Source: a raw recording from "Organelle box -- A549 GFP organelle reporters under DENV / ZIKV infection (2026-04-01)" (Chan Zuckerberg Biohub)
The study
Live A549 human lung adenocarcinoma cells, each well carrying one GFP-tagged organelle marker (SEC61B, TOMM20, EEA1 or CLTA), were imaged in 3D on a spinning-disk confocal in uninfected, Dengue-virus and Zika-virus wells.

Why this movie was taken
It is one of 17 Dengue fields with the EEA1 marker (wells C3, C4; this is C4), in a collection for comparing organelles across conditions; Zika (17 fields) and uninfected (16) have the same layout and contrast. It was not picked for any event. Left: GFP-EEA1, a marker for early endosomes, as a maximum projection that may not span the whole cell depth, gamma 0.7; the brightest parts can saturate. Right: label-free phase, one plane. Four frames at 0, 6, 12 and 18 h after the first; filming began a few hours after virus was added, exact delay and dose not given. 0.352 µm per pixel; no scale bar or clock mentioned. No channel shows which cells are infected. Cells can move, divide or detach unseen between frames. Bleaching, drift and focus are uncorrected.

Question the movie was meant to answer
In a Dengue-virus well, do the EEA1 signal (amount, brightness, distribution) and the cells' shape, number and attachment change over 18 h, or stay the same?

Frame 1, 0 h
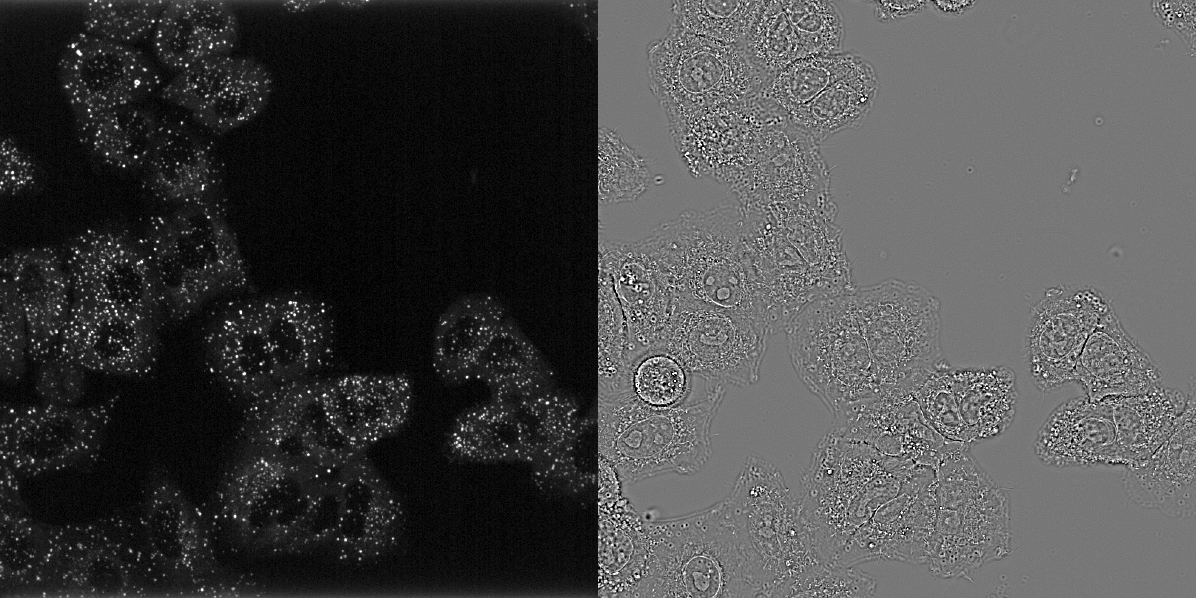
These A549 lung epithelial cells are sorting the cargo they take in through early endosomes. EEA1 binds these membranes through the lipid PI3P and active Rab5, and tethers vesicles so that they fuse. In other work, dengue virus enters by clathrin-mediated endocytosis, passes through Rab5-positive endosomes and fuses mostly from acidified late ones, within about 17 minutes of infection (PMC2592694); it then replicates on remodelled ER. Because filming began hours after virus was added, the movie mainly tests whether the endosome system and the cells hold up as any infection progresses, rather than the first entry.

At this point the cells look healthy: they lie flat in cohesive islands with thin lamellae at their free edges, intact nuclei and ample open substrate, including a bare patch already ringed by cells. GFP-EEA1 marks many separate puncta dispersed through the cytoplasm, over a faint haze that is probably unbound cytosolic protein. Nuclei are largely free of signal; puncta over them probably lie above or below in the projection. Neighbours differ in puncta density and brightness, which may reflect expression or cell thickness and does not identify infected cells. One rounded cell shows no nuclear outline. Its EEA1 haze spans the interior but thins along a central band, as condensed chromosomes on a plate would exclude it, and its few puncta are faint. It is therefore probably in mitosis, though loss of attachment is not excluded.

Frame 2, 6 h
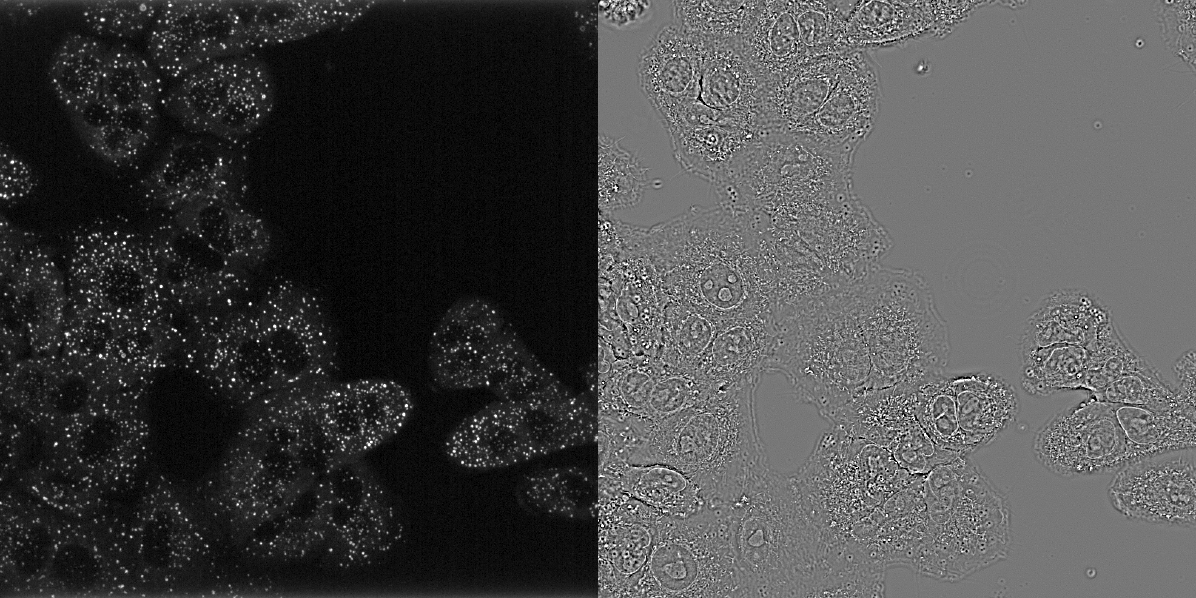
The A549 cells are dividing and spreading, with no clear sign of virus-induced damage at this stage. Where the rounded cell sat, two flat neighbouring cells with small, intact nuclei now lie, so it was most likely in mitosis rather than losing attachment. At several other sites, including the cell just above it, one large nucleus has been replaced by two smaller ones side by side, and a two-nucleus cluster in the detached island now seems to hold four. These are probable divisions completed unseen between frames, although cells sliding together could mimic some. The pair from the rounded cell carries dim EEA1 puncta at about the field's usual density. The pair above carries bright, crowded puncta like the cell it replaced, as expected if daughters share the parent's endosomes.

Spreading lamellae, probably driven by actin, have shrunk the bare patch already ringed by cells at 0 h from about 1,450 to 470 µm². Cells have also moved in at the edges of the field. Cells now cover about 62% of it, up from 55%, while puncta per covered area stay near 7 per 100 µm², so the extra signal comes mainly from more cell area.

EEA1 remains on separate puncta through the cytoplasm, with nuclei mostly dark and no lasting perinuclear clump or loss into diffuse haze. Rab5- and PI3P-dependent recruitment therefore probably persists. This stability cannot tell whether these cells are uninfected or infected without visible endosome disruption.

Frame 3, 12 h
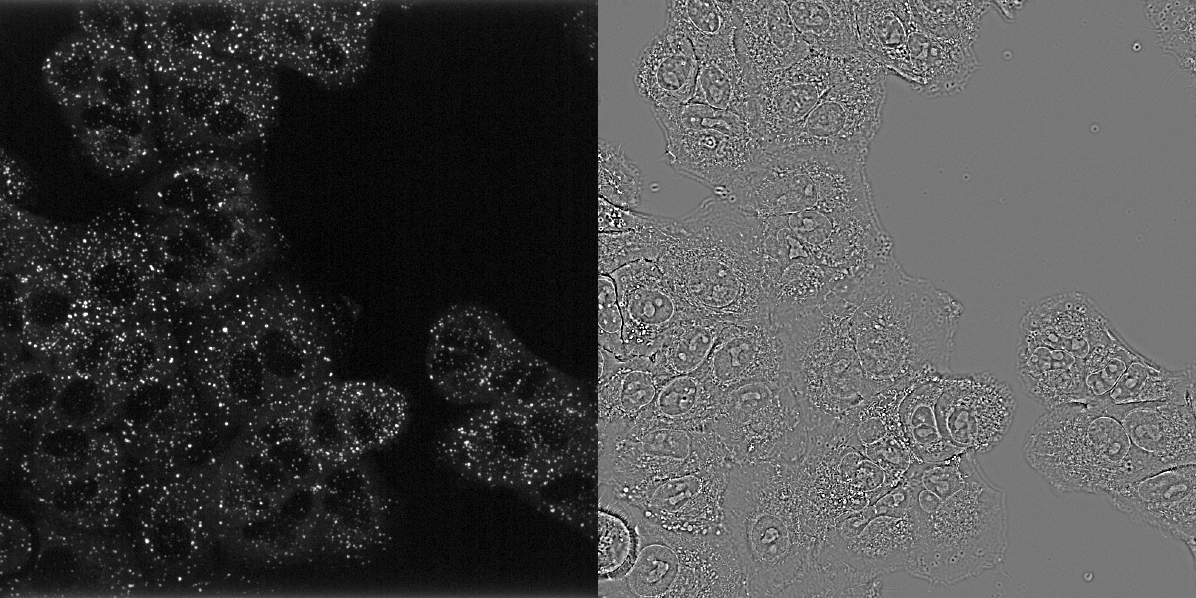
The A549 cells are still closing their epithelial sheet, so adhesion and motility hold up at 12 h. Neighbouring cells have covered the remaining bare patch, probably by lamellipodial crawling. The new cover is thin, yet it already holds EEA1 puncta at about the field's usual density, only somewhat dimmer, so endosomes have come in with the advancing cytoplasm. On the open side of the sheet, a cell facing the detached island has pushed out a lamella with a small ruffled tip.

At the border of the main island, one cell is now rounded over a fringe of fine fibres, with weak EEA1 haze and few puncta. Mitotic rounding is plausible given the probable earlier divisions, but detachment or death cannot be excluded from one frame. Flat cells with intact nuclei lie beside it. A nearby flat cell has gained a row of refractile beads along one margin, which could be small blebs or vesicles.

EEA1 stays on discrete, dispersed puncta around dark nuclei, so its membrane recruitment appears to persist. Some cells in the main island carry more large, bright puncta than before, perhaps from homotypic fusion or vesicles clustering closer than the resolution. Others look sparser or dimmer, and the field's puncta density and typical brightness are almost unchanged, so there is no uniform shift that would point to infection.

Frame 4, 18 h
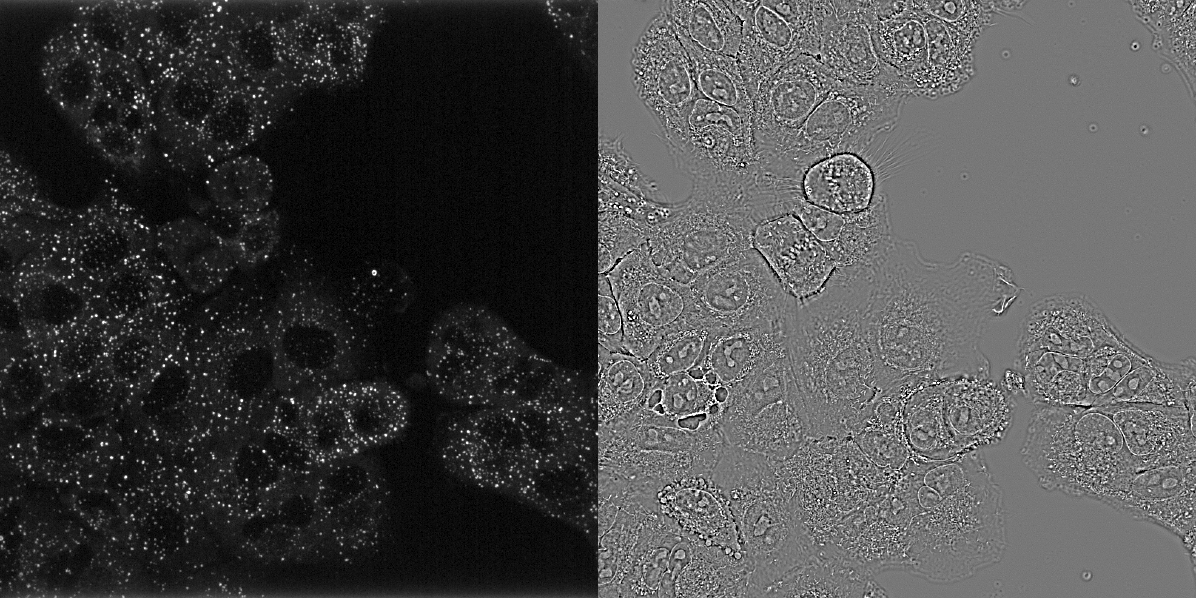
Two A549 cells in the bridge between islands are in mitosis. One is nearly spherical and still tethered to the substrate by fine retraction fibres; the other is contracted and angular. Label-free phase shows a row of short dense bars across the middle of the angular cell and a similar, less regular row in the spherical one, with no nuclear outline in either, as expected for condensed chromosomes gathered on a spindle after the nuclear envelope breaks down. The EEA1 haze fills both cells, thinning over the bars in the spherical one, and puncta remain but are fewer than in most flat neighbours. Early death is therefore unlikely. The cell rounded at 12 h is gone, and more, smaller nuclei lie in flat cells there, which favours division over loss.

The lamella facing the detached island has advanced about 20 µm since 12 h, faster than before, and ends in a folded edge that is probably ruffling. It holds one bright EEA1 structure about 9 µm behind the fold, striking in such thin cytoplasm but no larger than the largest in cell bodies at 0 h. An enlarged endosome or vesicle cluster is likelier than a young macropinosome: in A431 cells, enlarged peripheral Rab5-positive structures carried Rabankyrin-5 without detectable EEA1 (PMC514490).

One main-island cell has opened several gaps or vacuoles at its borders that were absent at 12 h, suggesting local junction loosening. Another's refractile beads, partial at 12 h, now ring it. Elsewhere, attachment and dispersed EEA1 puncta persist. Over 18 h, the field shows no general endosome collapse or cell loss, but cannot establish whether these cells were infected.

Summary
EEA1 gathers on early endosomes by binding PI3P and active Rab5, and tethers vesicles for fusion as A549 cells sort internalised cargo. At 0 h the cells form flat, cohesive islands with dispersed EEA1 puncta around a bare patch; one rounded cell, probably in mitosis, has dim haze and few faint puncta. By 6 h two flat cells lie where it was, nuclei have doubled at several other sites, probably by division, and the patch has shrunk to about a third. By 12 h neighbours have covered it, probably by crawling, and another cell has rounded. By 18 h flat cells with small nuclei lie at that site, and two neighbours in the bridge between islands are in mitosis, with chromosome bars and hazy EEA1. A lamella has advanced about 20 µm toward the detached island; one main-island cell has gapped borders, and another's beads, partial at 12 h, now ring it. Throughout, most cells keep discrete puncta around dark nuclei, so endosomal recruitment of EEA1 probably persists while the epithelium divides and spreads.

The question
The movie answers the descriptive question partly. EEA1 remains mostly punctate and dispersed, without general collapse, lasting perinuclear clumping or loss into haze; only rounded cells depart clearly from this. Cell cover rises from about 55% to 68% of the field, and detected puncta rise with it, by about a fifth, while puncta stay near 7 per 100 µm² of cell area and their typical brightness changes by about 5% or less. The signal thus grows mainly because cells spread, divide and enter. Values per cell are unresolved without segmentation, and bleaching and focus are uncorrected. Cells stay largely attached. Two uninfected fields show a similar puncta density (5.7 to 6.9), mitotic cells with the same haze, and cells with beaded borders, so none of these is specific to dengue. No frame identifies infected cells, so neither the changes nor the stability can be attributed to the virus. That needs infection staining and all fields of each condition.

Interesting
1. Rounded cells at 0 and 18 h show hazy EEA1 with few puncta and signs of aligned chromosomes, and rounded cells in uninfected wells look alike. EEA1 may partly leave membranes during mitosis, or endosomes may lie outside the projected depth. Confidence: high that the 18 h pair is mitotic, moderate for the 0 h cell, low on mechanism. Test: image full-depth stacks every few minutes with a chromatin marker and a PI3P probe.

2. Open substrate fills less here (cover up 13 points) and in three other Dengue fields (14 to 17) than in two uninfected fields (27 to 29). This could be slower spreading or division, or simply starting density, since two of the Dengue fields began fuller; fields within a well are not independent. Confidence: low. Test: compare all fields matched for starting cover, counting nuclei and divisions, with infection staining.

3. One main-island cell has gapped borders at 18 h that were closed at 12 h. This could mean junction loosening, vacuoles or a local virus effect. Confidence: high that the border changed, low on cause. Test: label E-cadherin, membrane and fluid-phase dextran, stain viral NS3 or envelope protein afterwards, and compare frequency in uninfected wells.

